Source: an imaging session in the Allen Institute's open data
# Layer 6 feedback neurons often answer a grating in pulses when the mouse sits still

The neurons that send the visual cortex's reply back to the thalamus had two ways of responding in this mouse. While it ran, a drifting grating raised their activity to a smooth plateau. While it sat still, the same gratings broke that plateau, on half of the trials, into a train of pulses at four to five per second. The pulses were larger than the ordinary visual response. The stimulus set their tempo, the cells tuned to the stimulus carried them, and they stopped when the mouse so much as twitched the wheel.

All measurements below come from one hour in one animal. Results from other work and guesses about mechanism are marked as such.

## The circuit and the experiment

Corticothalamic neurons sit in layer 6, the deepest layer of cortex. Other work has shown that they excite the thalamic relay cells that feed the cortex, and also the thalamic reticular nucleus, which inhibits those relay cells. They recruit inhibition within the cortex too. They are therefore placed to control how much visual input gets through, and when. In anaesthetised mice they fire very sparsely, are sharply tuned to orientation and direction, and receive input from higher visual and retrosplenial cortex (Vélez-Fort and colleagues, 2014).

Here the Ntsr1-Cre line, which marks these neurons, drove the fast calcium indicator jGCaMP8s in a seven-month-old male. A two-photon microscope followed a 400 µm square of primary visual cortex for 63 minutes. Three deep planes, at nominal depths of 402 to 465 µm, held 414 cell bodies once likely duplicates were set aside. That is shallow for layer 6, so the cells' identity rests on the genetic label. Three more planes, at 27 to 77 µm, showed fine labelled processes in and near layer 1.

Each plane was imaged 14 times a second. The deep planes took turns, so their shared activity was sampled 43 times a second. The clearest view of that shared activity is the neuropil, the mesh of labelled dendrites and axons between the cell bodies. Its percentage changes include background light and are not comparable with those of cell bodies.

The mouse had no task and was free to run on a wheel, which it did for 16% of the time. Gratings drifted in eight directions for two seconds each, with one second between them and an occasional blank trial. They varied either in contrast (5 to 80%, drifting at one cycle per second, or 1 Hz) or in drift rate (1 to 15 Hz, at 80% contrast). Six minutes of grey screen divided the session in two. The logged grating times ran one second late throughout. Allowing for that, the neuropil starts to respond about 35 ms after a strong grating appears.

## 1. Vision and stillness together release a rhythm

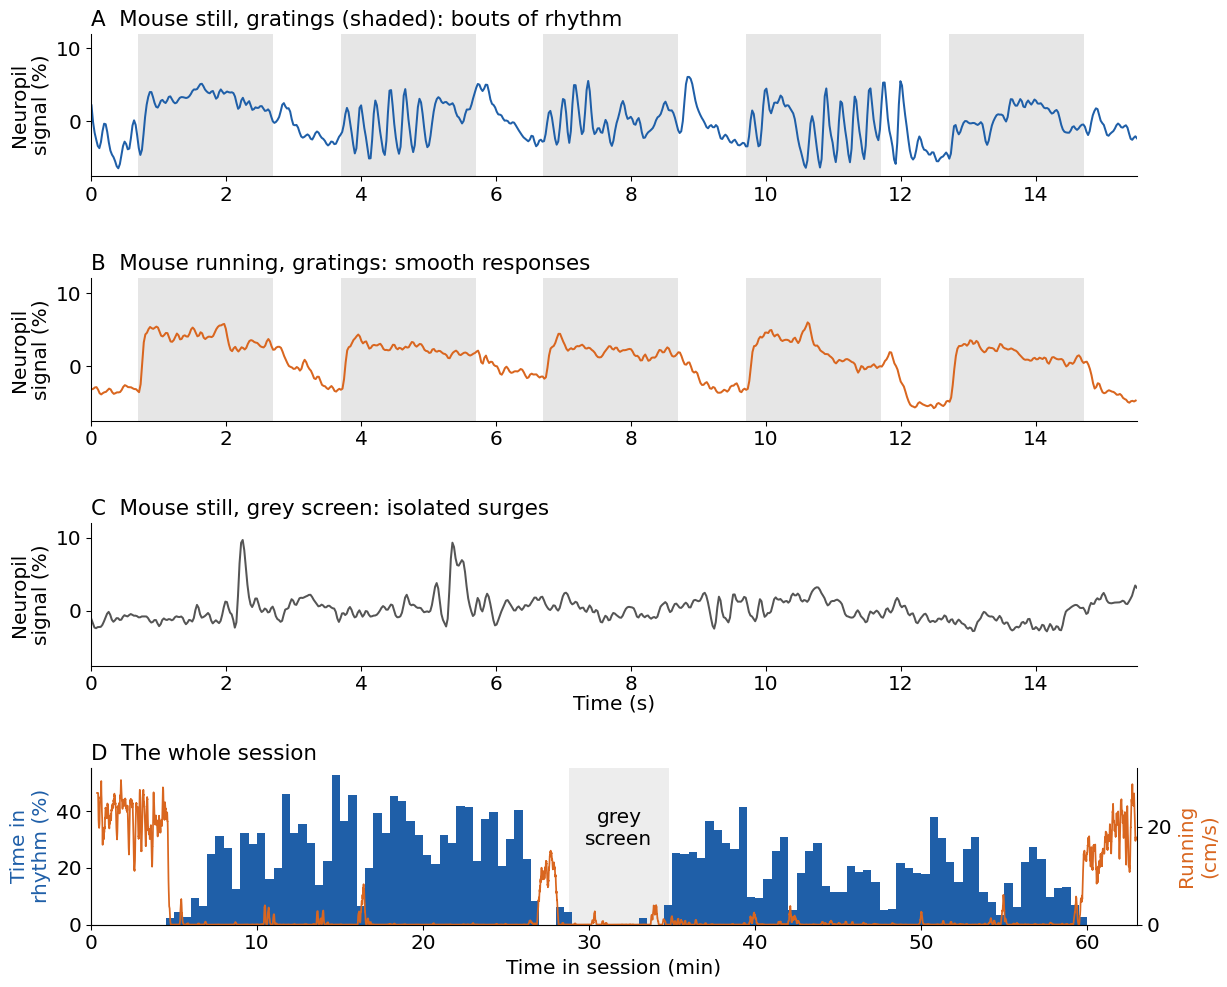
The deep neuropil produced 576 bouts of rhythm, a bout being at least three deep troughs in quick succession. The median bout ran at 4.4 Hz for five cycles, or 1.1 seconds, and the longest had 14 cycles. During the grating blocks, bouts filled 26% of the time that the mouse spent still.

The rhythm was no small ripple. A high-contrast grating without a bout raised neuropil fluorescence by 4.5%. During a bout, each cycle swung it by 7.7%, and the troughs fell back to the level seen before the grating appeared. Several times a second, the neuropil's visual response was briefly cancelled, although the tuned cell bodies kept about half of their peak signal through each trough.

Bouts occurred during 400 of 800 gratings shown to the still mouse, and during none of 183 shown while it ran. Running came at the start, middle and end of the session, so slow drift cannot explain the difference. Stillness alone was not enough. None of 21 blank trials held a bout, and 319 seconds of stillness in front of the grey screen held just one. The population produced isolated surges there, and at most weak trains: halving the required trough depth yields 17 grey-screen bouts, against virtually none during running. Stronger gratings were better triggers, with bouts on 16% of still trials at 5% contrast and 61% at 80%.

This is probably the 3–5 Hz oscillation known from electrical recordings in awake mouse visual cortex, although an effect of the transgenes is not excluded. Visual stimuli can evoke that oscillation, and it has been likened to the human alpha rhythm. Einstein and colleagues (2017) found it about equally often at high and low arousal, so its strict dependence on stillness here may not hold generally. Its origin is disputed. Nestvogel and McCormick (2022) tied it to the loop between thalamus and cortex, while Zimmerman and colleagues (2025) argued that a similar, experience-dependent rhythm does not arise in the thalamus. This session cannot locate the pacemaker. It does show that the cortex's feedback neurons are deeply engaged, so the thalamus presumably receives their output in pulses.

## 2. The stimulus sets the tempo without dictating the beat

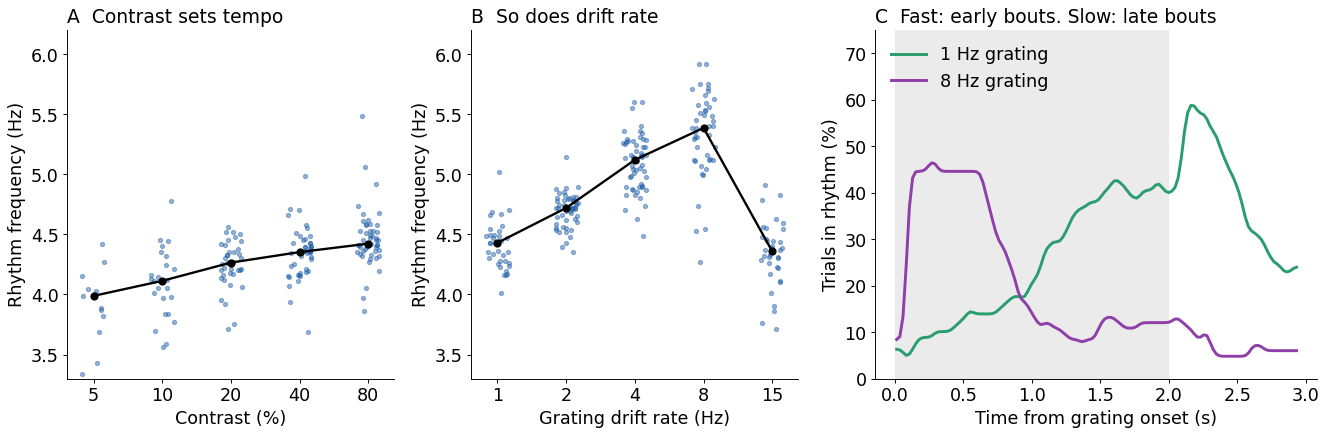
The circuit did not ring at one fixed frequency. Its tempo rose from 4.0 Hz at 5% contrast to 4.4 Hz at 80%. Drift rate mattered more. Gratings drifting at 1, 2, 4 and 8 Hz produced rhythms of 4.4, 4.7, 5.1 and 5.4 Hz, and at 15 Hz the rhythm dropped back to 4.4 Hz. The same pattern appeared in both halves of the session. Cycles that came after the grating had gone ran at 4.0 Hz.

The neurons were not simply following the passing stripes. An eightfold change in drift rate moved the tempo by only about a fifth, and a 4 Hz grating produced a 5.1 Hz rhythm. A likely explanation is an internal oscillator in which each pulse triggers a pause, and stronger input ends the pause sooner. One result goes against the simplest version of this idea. The 15 Hz gratings drove the cell bodies almost as strongly as the 8 Hz gratings did, yet gave a rhythm a full hertz slower. Whatever sets the tempo, it is not just the mean activity of these neurons.

Drift rate also shaped when bouts came. An 8 Hz grating launched a bout at its onset on 41% of still trials, against 8% for a 1 Hz grating (about twice that when the same slow grating appeared in the contrast series). Across stimuli, such bouts reached their first trough about 220 ms after the grating appeared. Slow gratings tended to bring the rhythm on late, and it often rang on for two or more cycles after they vanished. That happened on 42% of trials at 1 Hz, but on about 5% or fewer at 8 and 15 Hz. The neuropil response to slow gratings sagged over the two seconds, whereas the response to fast ones held up. One guess is that both an abrupt rise and a decline in input can tip the circuit into oscillating, while strong sustained input steadies it.

## 3. The cells are narrow in orientation and favour fast motion

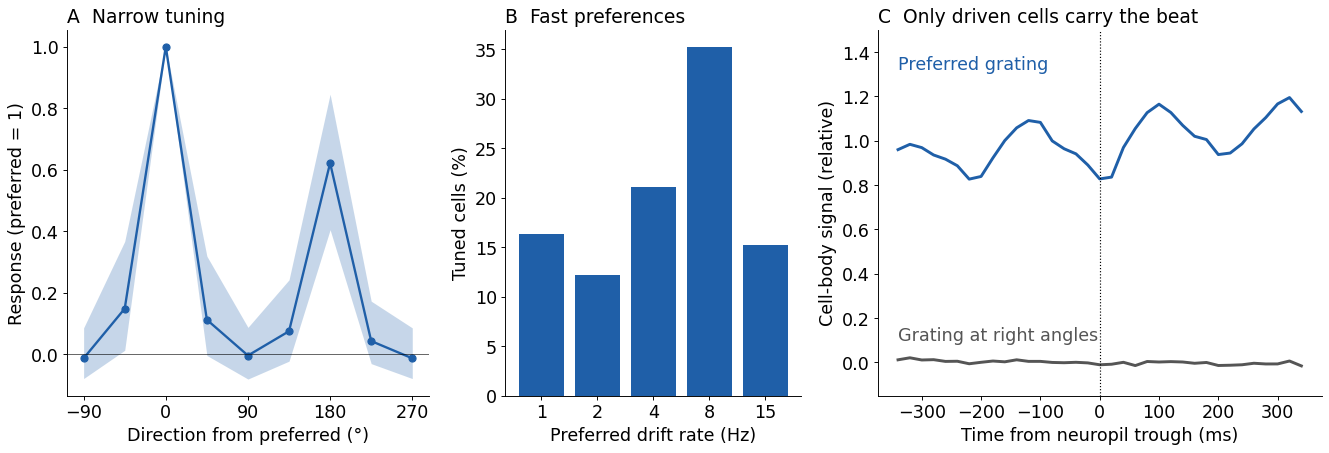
Beneath the shared rhythm lay a precise visual code. The gratings modulated 92% of the cells. In all, 270 cells (65%) had a repeatable excitatory response pattern, and these are the "tuned cells" below. Their median best response was a 68% rise in fluorescence. Turning the grating by 45° cut the response to 11–15% of its peak, and turning it by 90° abolished it. These tuning figures come from trials other than those that identified each cell's preference.

The sharp orientation tuning agrees with the anaesthetised recordings, but direction tuning was modest. The opposite direction still gave 62% of the peak response, and only 16% of tuned cells favoured one direction by more than three to one.

The cells accepted a wide range of drift rates but leaned towards fast ones. The commonest preference was 8 Hz (35% of tuned cells), and another 15% preferred 15 Hz. The population responded twice as strongly at 8 Hz as at 1 Hz, even when the mouse was still. The cells were also sensitive to faint patterns: a 5% contrast grating evoked 43% of the response to an 80% one.

One showing of a strong grating detectably activated only 10–14% of the cells, although about a quarter responded when its repeats were averaged. One showing of a 5% grating activated 4%, against 1% on blank trials. Yet the population identified which of the eight directions was shown on 98% of held-out trials, and on 88% even at the lowest contrast. A high firing threshold acting on tuned input would plausibly produce such a sparse, clean code.

Cells with the same preference were scattered. Two tuned cells shared an orientation 25% of the time, which is chance, whether they were neighbours or far apart. Cells driven by the same grating did fluctuate together modestly from trial to trial, with a correlation of 0.10, against 0.02 for cells with perpendicular preferences. Shared input, or a shared gain acting on whichever cells are firing, could each account for that.

## 4. The grating chooses which cells pulse

A population rhythm might sweep every cell along and blur this code. It did not (panel C above). When a bout occurred during a cell's preferred grating, the cell body's own signal rose and fell with each cycle, by about 30% of its visual response. When a bout occurred during the perpendicular grating, the surrounding neuropil oscillated nearly as strongly, but the cell body added almost nothing to it. Its swing was then about one twentieth of the preferred one with neuropil light fully subtracted, as in the figure, and a little over a quarter with a milder subtraction. The rhythm was stronger with the preferred grating in 94% of 265 cells. Calcium clears slowly from a cell body, so the underlying firing is probably interrupted far more completely than 30% suggests.

This contrast also argues against brain motion, breathing or blood flow as the source. Those would modulate a bright cell body whichever grating was on the screen.

The rhythm cost the cells little. For the same stimulus, the median tuned cell responded 11% less on trials dominated by a bout than on still trials without one. The direction of the grating could still be read out on 99% of trials with a bout. Einstein and colleagues also found reduced responsiveness during the oscillation, though here a dip in arousal could cause both the bout and the smaller response. The probable arrangement is that the rhythm reaches most cells, but mainly those already pushed near threshold by their preferred grating turn it into spikes. The feedback would then keep its content and change its timing.

## 5. The rhythm crosses the field and appears in layer 1

The rhythm was nearly, but not exactly, synchronous. After allowing for the microscope's scan, which runs along nearly the same axis, one side of the field led the other by about 11 ms over 400 µm, equivalent to a wave moving at roughly 4 cm per second. The same edge led in 91% of bouts. The visual response, by comparison, began across the field within about 2 ms, so the lag is unlikely to be a timing error, though by half its height that response too lagged by 5 ms in the same direction. The rhythm may spread from a consistent source outside the imaged patch, although so small a window gives only a rough speed.

The labelled processes near the surface pulsed in step with the deep planes, but weakly. Of 117 small segments, 115 rose and fell in the same phase as the deep neuropil, and 89 still did once the signal of their surroundings was subtracted. At 77 µm their swing was about twice that of their immediate surroundings, which light leaking from the deep planes would not readily produce. They shared little of the visual response, however, and on average did not brighten during gratings. Only 10% of the segments had a repeatable pattern of grating preferences, against 72% of cell bodies by the same measure, partly perhaps because their signals are faint. The rhythm thus seems to reach the layer where long-range cortical feedback arrives, but no segment was traced to its parent cell, and they need not belong to the neurons imaged below.

## 6. At a twitch, the population is excited and the rhythm stops

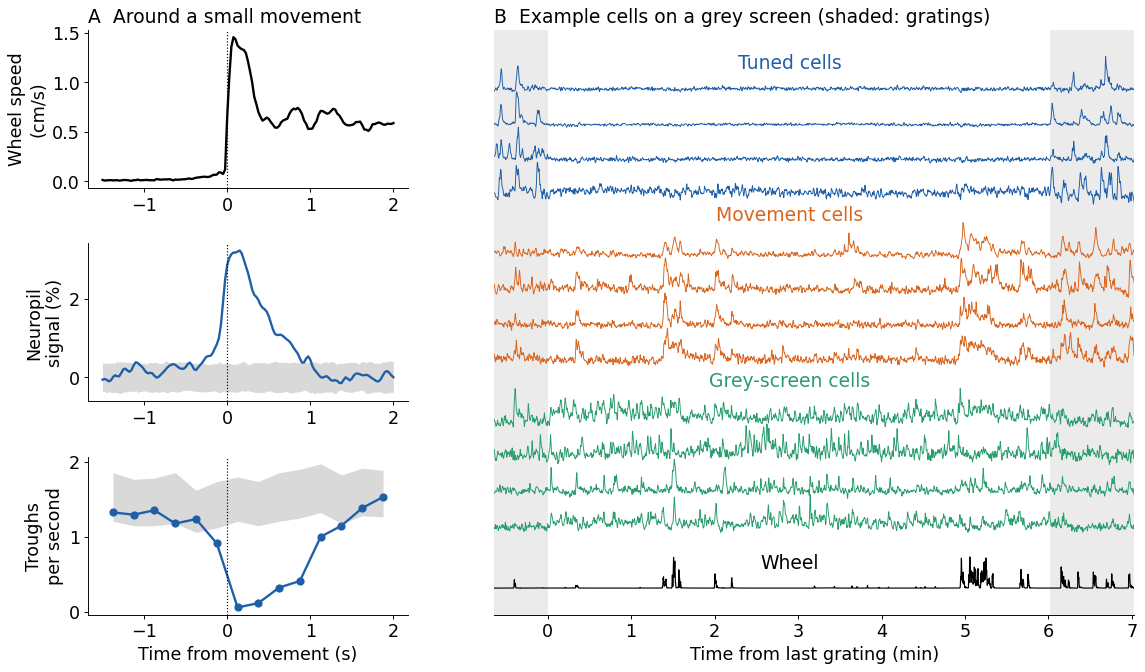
During the grating blocks the mouse moved the wheel 136 times after at least four seconds of rest. Most of these movements were tiny, with a median peak speed of 2 cm per second. Even so, the deep neuropil rose 3.2% above its level at matched moments without movement (grey bands in panel A), about 70% of the size of a strong visual response. The rise was detectable a quarter of a second before the wheel clearly moved, and reached half its height about 60 ms before.

The rhythm collapsed at the same time. Troughs normally came at an average of about 1.5 per second. They fell to 0.9 per second in the quarter second before the movement and to 0.06 in the quarter second after it. They were back near their usual rate within a second and a half. The interruption therefore begins ahead of the wheel and does not reset the circuit for long.

The extra activity favoured cells that were already responding. Cells whose preferred orientation was on the screen gained about six times as much as cells preferring the perpendicular one. Sustained running also enlarged preferred responses, by a median of 32% in the later runs. The opening run brought no clear gain, but the deep planes were then dimmer and still brightening, so the size of the running effect is uncertain.

A motor-related or arousal signal that depolarises cortex and thalamus would explain both the gain and the loss of rhythm. The lead over the wheel does not prove that these neurons anticipate movement. The wheel crept slightly beforehand, and the eyes, whiskers or posture may have moved earlier still.

## 7. On a grey screen most tuned cells fall silent and two minorities stay active

Without gratings, activity became concentrated in a few cells (panel B above shows clear examples). The median tuned cell produced 3.9 large calcium transients a minute during the neighbouring grating periods. In nearly six minutes of grey screen, 65% of tuned cells produced none, although single spikes could have been missed. The most active tenth of all cells supplied 68% of the transients on grey, compared with 28% during gratings.

One minority followed the animal. Sixty-three cells (15%) became active together whenever the mouse moved in front of the blank screen, each correlating with movement above 0.3. Chance would give about one such cell at most, and only five cells did the reverse, a lopsidedness that argues against shifts of focus. This was a stable trait: the strength of a cell's coupling to movement on grey predicted its coupling to brief movements during gratings, with a correlation of 0.81 across cells. The match was weaker once long runs were included. These cells form the upper end of a continuum, and 57% of them were also visually tuned.

A second, smaller minority preferred the empty screen. Fifteen cells (4%) produced a median of 4.6 transients a minute on grey and 1.2 during gratings. All were less active at high contrast than at low, and 13 remained so without any subtraction of neuropil light. Only one belonged to the movement group. Inhibition recruited by the grating-driven cells is a plausible cause of their suppression, but it was not measured.

## What this suggests about the feedback

In this mouse, the layer 6 population carried separable messages. Which cells were active specified the grating's orientation. Whether they were active steadily or in pulses reflected the animal's state, and the pulse rate depended on contrast and drift rate. When there was nothing to see, a minority went on signalling movement or the blank screen.

Other work shows that synapses from these neurons onto relay cells strengthen during sustained firing, while the inhibition they recruit weakens. Pulsed and steady feedback could therefore have quite different effects on the thalamus, even at similar mean rates. That remains a conjecture, since the thalamus was not recorded. Pupil size was unavailable, so movement cannot be separated from arousal. Familiar stimuli are also known to promote 5 Hz oscillations (Gao and colleagues, 2021), and one session cannot say whether earlier viewing made this mouse especially prone to them. Within the hour, repetition did not strengthen the rhythm: bouts accompanied 56% of still trials in the first half and 44% in the second.

